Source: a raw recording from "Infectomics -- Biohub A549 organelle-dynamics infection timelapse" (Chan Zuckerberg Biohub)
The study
Live human lung adenocarcinoma cells (A549) carrying fluorescent reporters are imaged in 3D over time on Mantis, a combined label-free and light-sheet microscope. With this marker the archive holds 30 fields with Zika virus at MOI 5 (five wells) and 6 uninfected fields (one well). Fields of one well can overlap, so they are not independent replicates.

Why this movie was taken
It is one infected field from a collection made to follow organelle and reporter dynamics during infection; it was not chosen for what it shows. Left: fluorescence, green = G3BP1 (cytosolic; gathers in stress granules), magenta = pAL17 (viral infection reporter). From general knowledge, not the record, such flavivirus sensors are anchored in the endoplasmic reticulum and move into the nucleus when cut by the viral protease. Right: label-free phase of the same field, one plane. 55 frames, 30 min apart, 3 to 30 h after infection (taking the archive's time as the first frame); 0.227 µm per pixel. The fluorescence is a projection that may not span the whole cell depth, shown at gamma 0.7 with fixed contrast; the brightest parts can saturate. Bleaching, drift and focus are uncorrected.

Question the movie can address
Do the distributions of G3BP1 and the infection reporter, and the cells' shape, change over this period, and if so when and in which cells?

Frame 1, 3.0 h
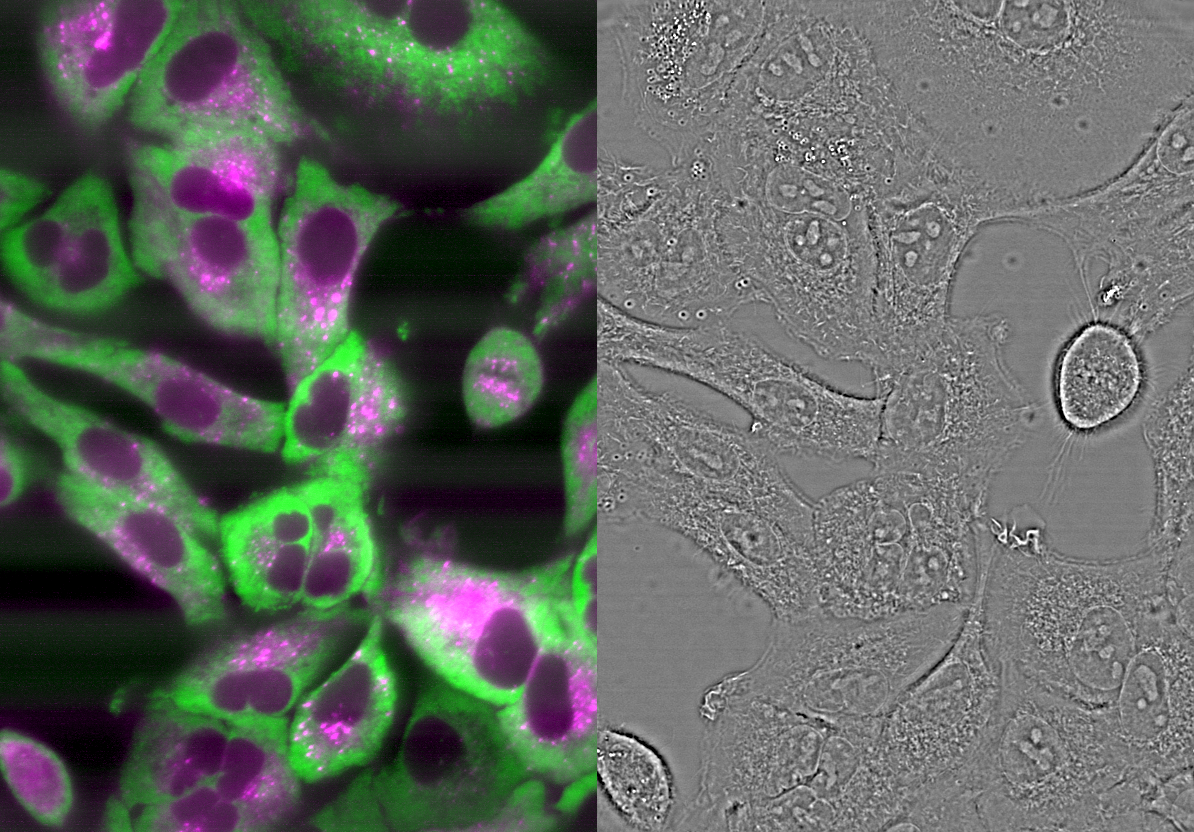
These A549 lung epithelial cells report on two sides of Zika infection. G3BP1 is an RNA-binding protein that stays dispersed in the cytosol until translation stalls, when it can condense with untranslated mRNA into stress granules; in other work, flaviviruses often suppress this response. The pAL17 sensor, if built like similar reporters, stays tethered to the endoplasmic reticulum until the viral NS2B-NS3 protease cuts it, freeing a fragment to enter the nucleus. Nuclear gain would therefore mark cells making viral protein, and the movie can show whether G3BP1 condensation or shape change accompanies it.

At 3 h, most cells look unstressed and uncleaved. G3BP1 fills the cytosol smoothly and is excluded from nuclei, without clear stress granules; the grainy texture in the large, thin cell at the top is ambiguous. The reporter is concentrated beside nuclei, partly in bright puncta that may be lysosomes or aggregates rather than ER, while nuclei remain comparatively dark. This fits entry and early translation, but cannot tell infected cells from uninfected ones. Expression varies between cells, so each needs its own baseline. Most cells are spread, with prominent nucleoli; several have multiple or lobed nuclei. One rounded cell held by retraction fibres is probably in mitosis, its reporter puncta flanking a dark central band that is likely chromosomes, so rounding alone does not mean viral damage.

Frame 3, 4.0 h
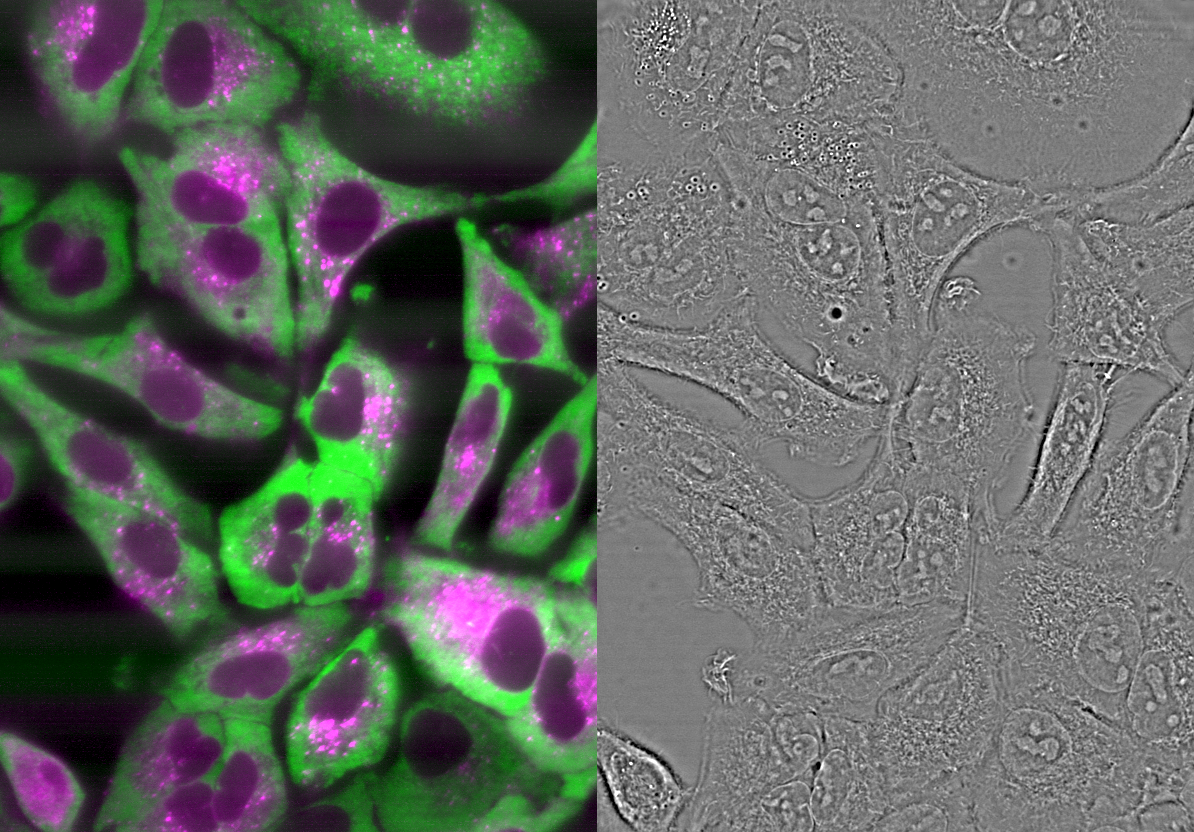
The rounded cell completed mitosis, confirming the earlier reading. By 3.5 h two daughters sat end to end, joined at a narrow cleavage site, each with a re-formed nucleus that excludes G3BP1. By 4.0 h they had flattened and lengthened, presumably as they rebuilt adhesions. Both daughters carry reporter puncta; in the lower one they cluster beside the nucleus, perhaps where its Golgi and lysosomes are regrouping around the centrosome. Division within an hour shows that any infection of this cell had not blocked late mitosis.

The daughter nuclei looked somewhat hazy in the reporter channel at 3.5 h and clearer at 4.0 h. Overlying cytoplasm in these still-thick cells probably explains this better than protease cleavage, which should give lasting nuclear gain.

Elsewhere, nuclei remain reporter-poor and G3BP1 remains diffuse, so neither cleavage nor a clear stress-granule response is evident. Neighbours mostly just migrate: one upper cell pushes a tapered process toward the cell across the gap.

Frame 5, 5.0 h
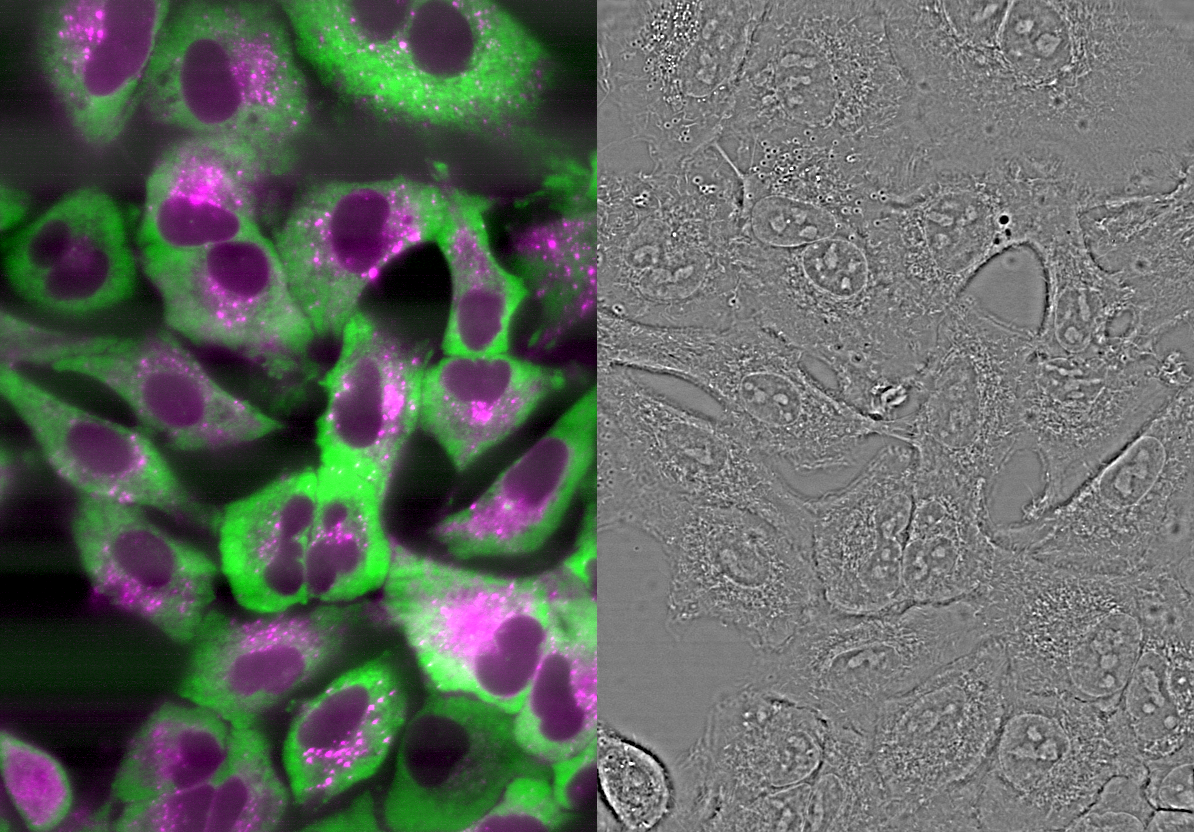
The two daughters are re-spreading and rebuilding interphase polarity. They still meet end to end, but their nuclei now sit close to the shared border. In the lower daughter, reporter puncta gather in an indentation of the nucleus on the side away from its sister; the upper daughter's reporter also lies mostly on its far side. This mirror arrangement probably reflects centrosomes and Golgi leading each daughter outward, though neither is labelled. The lower cell shortens and widens to meet the bright neighbour beside it, while the upper one stretches until it touches the cell across the gap, enclosing a patch of bare substrate.

The daughter nuclei stay darker than the reporter-rich cytoplasm, weakening further the case for cleavage. Pale puncta in the G3BP1-rich neighbour resemble its reporter puncta overlying bright cytosol, so they are not good evidence of stress granules. The compact cell at the lower left has reporter signal across its centre, but its thickness could explain that.

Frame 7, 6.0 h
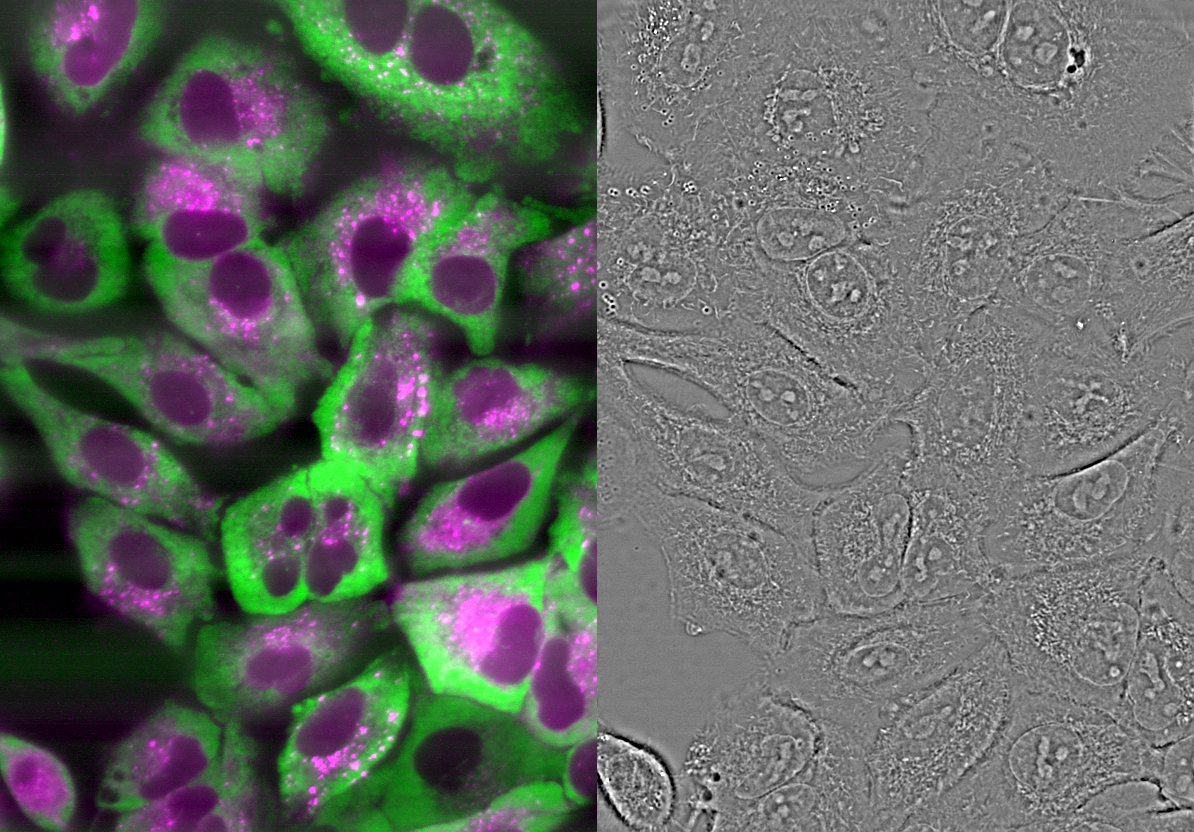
The epithelial cells are closing the small gaps in their sheet. The upper daughter pulls its body and nucleus along the process it had extended, and together with the cell across the gap and the G3BP1-rich neighbour below, it shrinks the bare patch by 5.5 h and almost eliminates it by 6.0 h. A second patch beside that neighbour fills by 5.5 h in phase yet stays dark in fluorescence, so a thin lamella probably covered it. The daughters now draw apart, the upper trailing a short tail toward its sister; whether abscission is complete cannot be judged.

In the G3BP1-rich neighbour, the reporter puncta become larger and line up along one side. Enlarging lysosomes or reporter aggregates are plausible. Some look pale, but they match reporter puncta, so stress granules remain unproven. Its nucleus looks hazy, probably from overlying cytoplasm. The lower daughter is different: its nuclear reporter has risen by about a quarter since 5.0 h and now slightly exceeds the cytoplasm around it, while G3BP1 signal over the nucleus has stayed level, so thicker cytoplasm is a poor explanation. A first cleaved fragment may be entering this nucleus, though the gain is still small. Her sister's nucleus and most others show no such rise.

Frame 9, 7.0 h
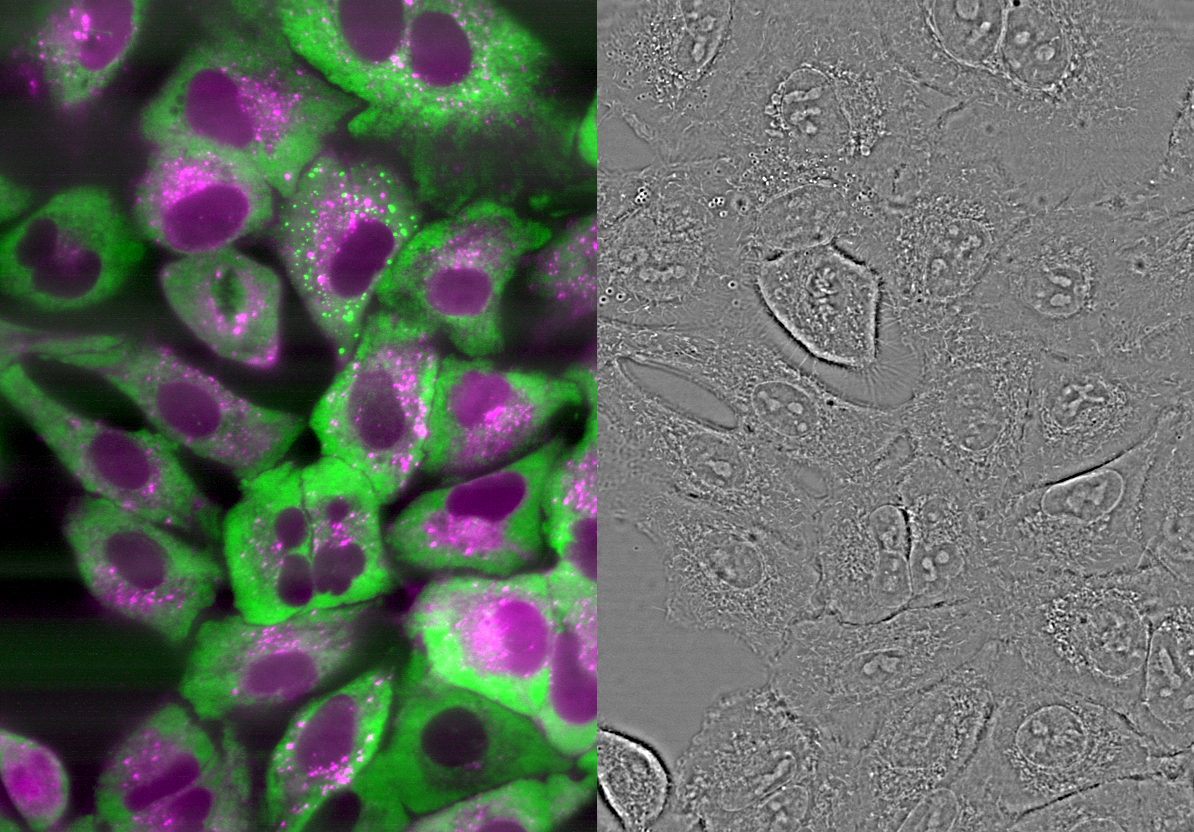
One lung epithelial cell has switched on a clear stress-granule response. The cell that met the upper daughter across the closing gap has smooth G3BP1 at 6.5 h; by 7.0 h it holds dozens of compact G3BP1 granules, many toward its periphery, and its diffuse cytosolic pool has dimmed. The granules are separate from the reporter puncta, unlike the earlier pale spots. Such condensation usually follows stalled translation, and PKR sensing viral double-stranded RNA is one possible trigger. Its nucleus stays reporter-poor, so infection is unproven. Its neighbours, under the same medium and light, stay smooth, which favours a cause within this cell.

The cell next to it has entered mitosis. Its interphase nucleus at 6.5 h is replaced by a dark band, likely aligned chromosomes, flanked by reporter puncta, while the body rounds up and leaves retraction fibres across newly bared substrate.

The lower daughter of the first division keeps loading reporter into its nucleus, now roughly twice as bright as the surrounding cytoplasm away from its puncta, with no matching rise of G3BP1 over the nucleus. That fits cleaved sensor being imported better than cytoplasm lying over the nucleus, and would make this the earliest sign of viral protease here, in a cell whose G3BP1 stays smooth.

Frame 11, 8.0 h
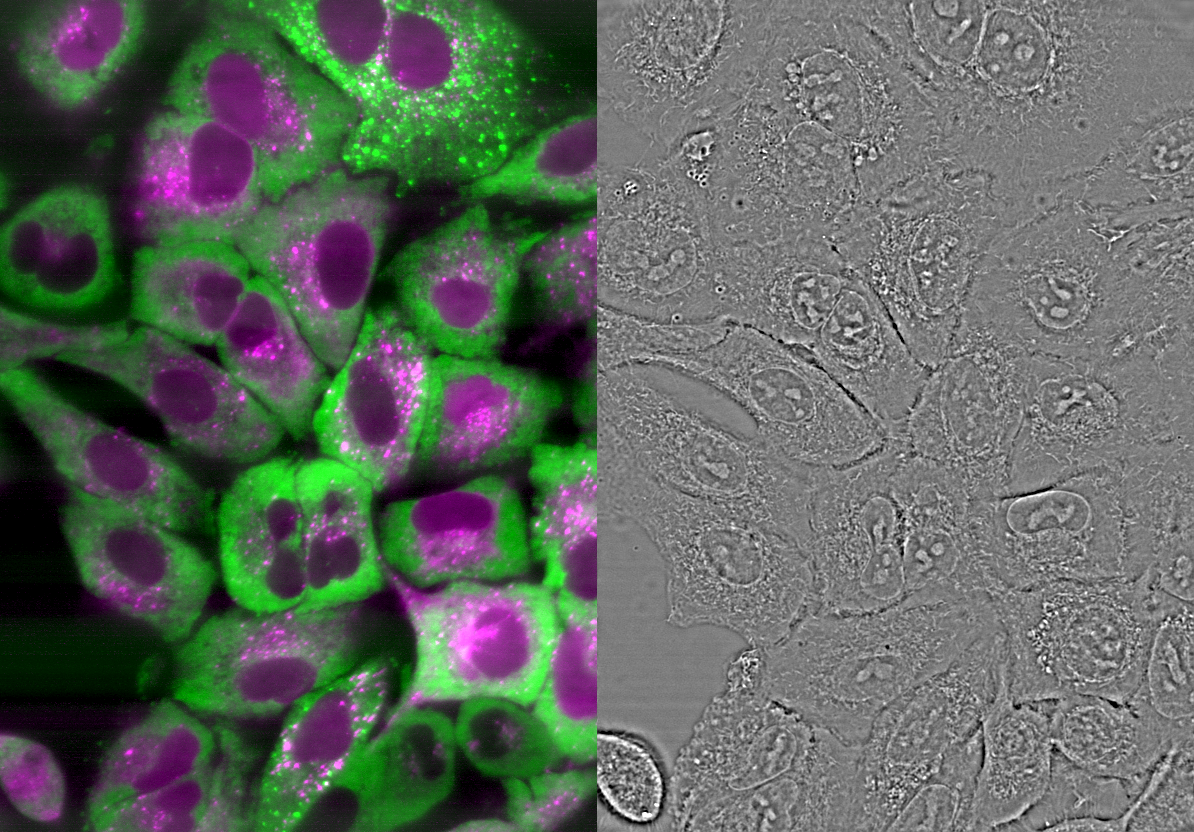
The stress-granule response is reversible and switches on in different cells at different times. In the first responder, granules thin out by 7.5 h and are essentially gone by 8.0 h, leaving smooth G3BP1 while its reporter puncta persist. This suggests translation resumed, perhaps because GADD34-directed phosphatase reversed eIF2α phosphorylation; hepatitis C virus-infected cells cycle granules this way.

The large, thin binucleate cell at the top still has mostly diffuse G3BP1 at 7.5 h, but by 8.0 h fills with granules of varied size, reaching far into its periphery. Such staggered timing favours cell-intrinsic triggers over a shared medium or light shock, though cells may differ in sensitivity. The two responders also differ in the sensor: the first keeps a reporter-poor nucleus throughout, whereas the binucleate cell's nuclear reporter has crept up by about a quarter since 7.0 h to slightly above its cytoplasm. Early cleavage may therefore accompany its granules, but the gain is too small to prove infection.

The mitotic cell has two daughters by 7.5 h, their nuclei nearly touching by 8.0 h. A reporter-poor cell at the lower right also rounds at 7.5 h and becomes two by 8.0 h. The first division's lower daughter still gains nuclear reporter, now nearly double its 5.0 h level, and her sister's nucleus has begun to brighten too.

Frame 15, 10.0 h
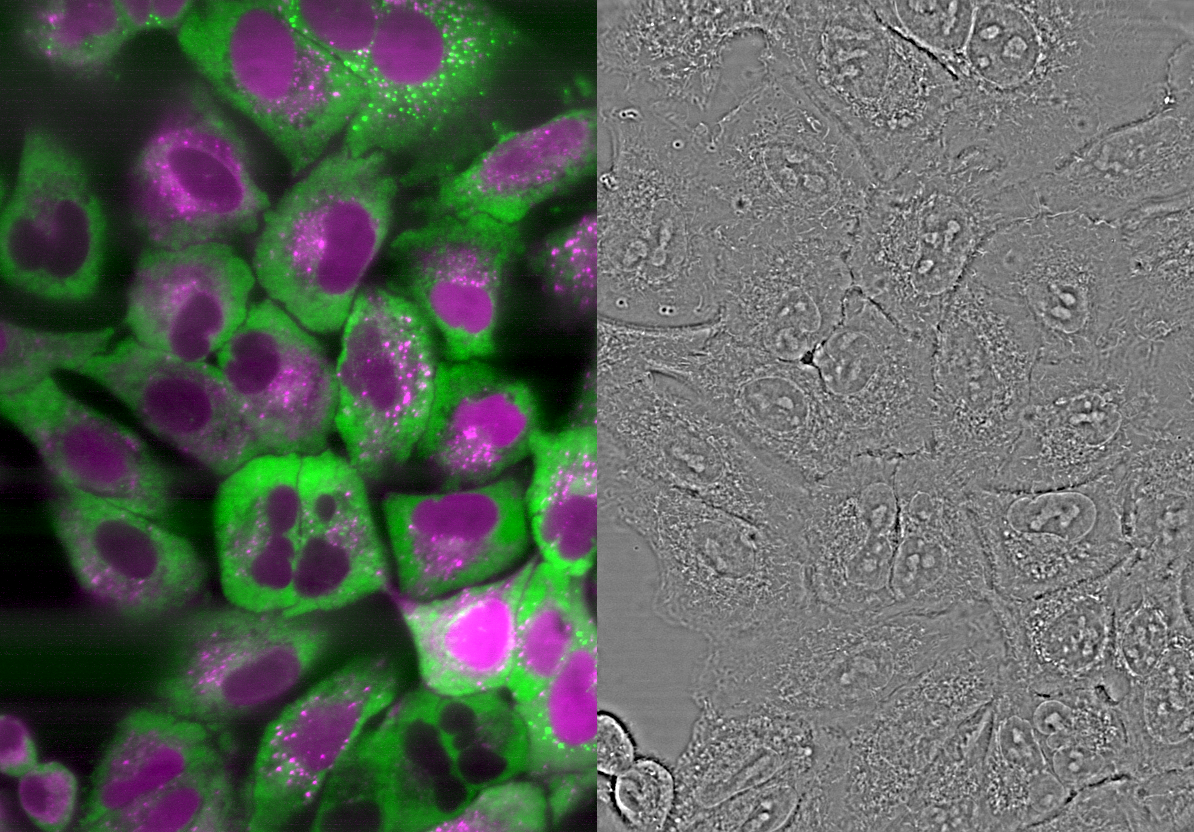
Viral protease activity now looks likely in several cells, because the sensor accumulates inside their nuclei. The reporter-rich cell at the lower right rounds up at 8.5 h, divides by 9.0 h, and by 9.5 h the left daughter's nucleus outshines its cytoplasm, with the right daughter's rising more modestly. Mitotic nuclear envelope breakdown could help the reporter get in, but the daughters of the division seen at 7.5 h keep dark nuclei, so division alone is not enough. Cleaved fragment made before mitosis, then imported as nuclei re-formed, would explain the speed.

The first division's daughters, hours past mitosis, show the same gain without a fresh division: the lower nucleus has doubled since 5.0 h and the upper has followed about two hours later, both now several times brighter than the cytoplasm beside them. Both sisters responding suggests inherited infection.

The binucleate cell keeps its granules through 10.0 h, though fewer, so its response outlasts the first responder's. Its nuclei now hold more reporter than its cytoplasm, as does the nucleus of its still-smooth neighbour, so cleavage is probably under way in both. Sparse G3BP1 puncta also appear near a right-edge cell with a bright nucleus. Most reporter-positive cells keep G3BP1 smooth, so cleavage and granules are not tightly coupled.

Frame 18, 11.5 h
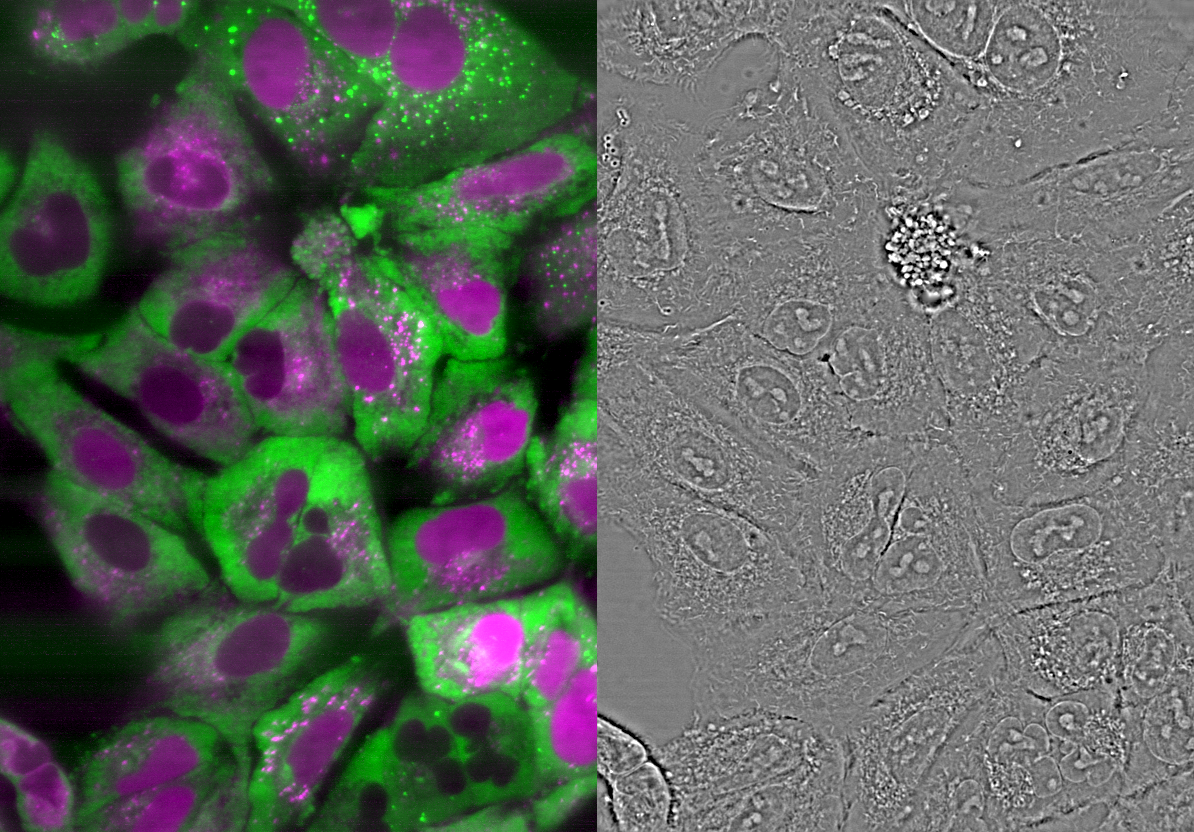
One lung epithelial cell dies, probably by apoptosis, and its neighbours close the gap. At 10.0 h it is spread, with smooth G3BP1; by 10.5 h it has retracted and bleb-covered, and by 11.0 h it is a compact cluster of vesicles. Such blebbing usually follows caspase-driven actomyosin contraction, though no caspase marker is present. It is the first granule responder, so dissolved granules did not guarantee recovery. Its nuclear reporter had crept up by almost half between 7.0 and 10.0 h, ending only modestly above its cytoplasm, which leaves infection plausible but unproven. The G3BP1-rich neighbour extends up to the remains as adjoining cells spread into the space; engulfment is not evident.

Stress granules are spreading to more cells. The binucleate cell keeps bright ones. Its mononucleate neighbour gains them by 11.5 h, about two hours after its nucleus had filled with reporter, so here cleavage came before granules. One reporter-poor daughter at the lower right forms a scatter at 11.0 h with dark nuclei, and a right-edge cell shows fine puncta from 11.0 h. The first division's daughters retain nuclear reporter while their G3BP1 stays smooth, so lasting cleavage still does not require visible granules.

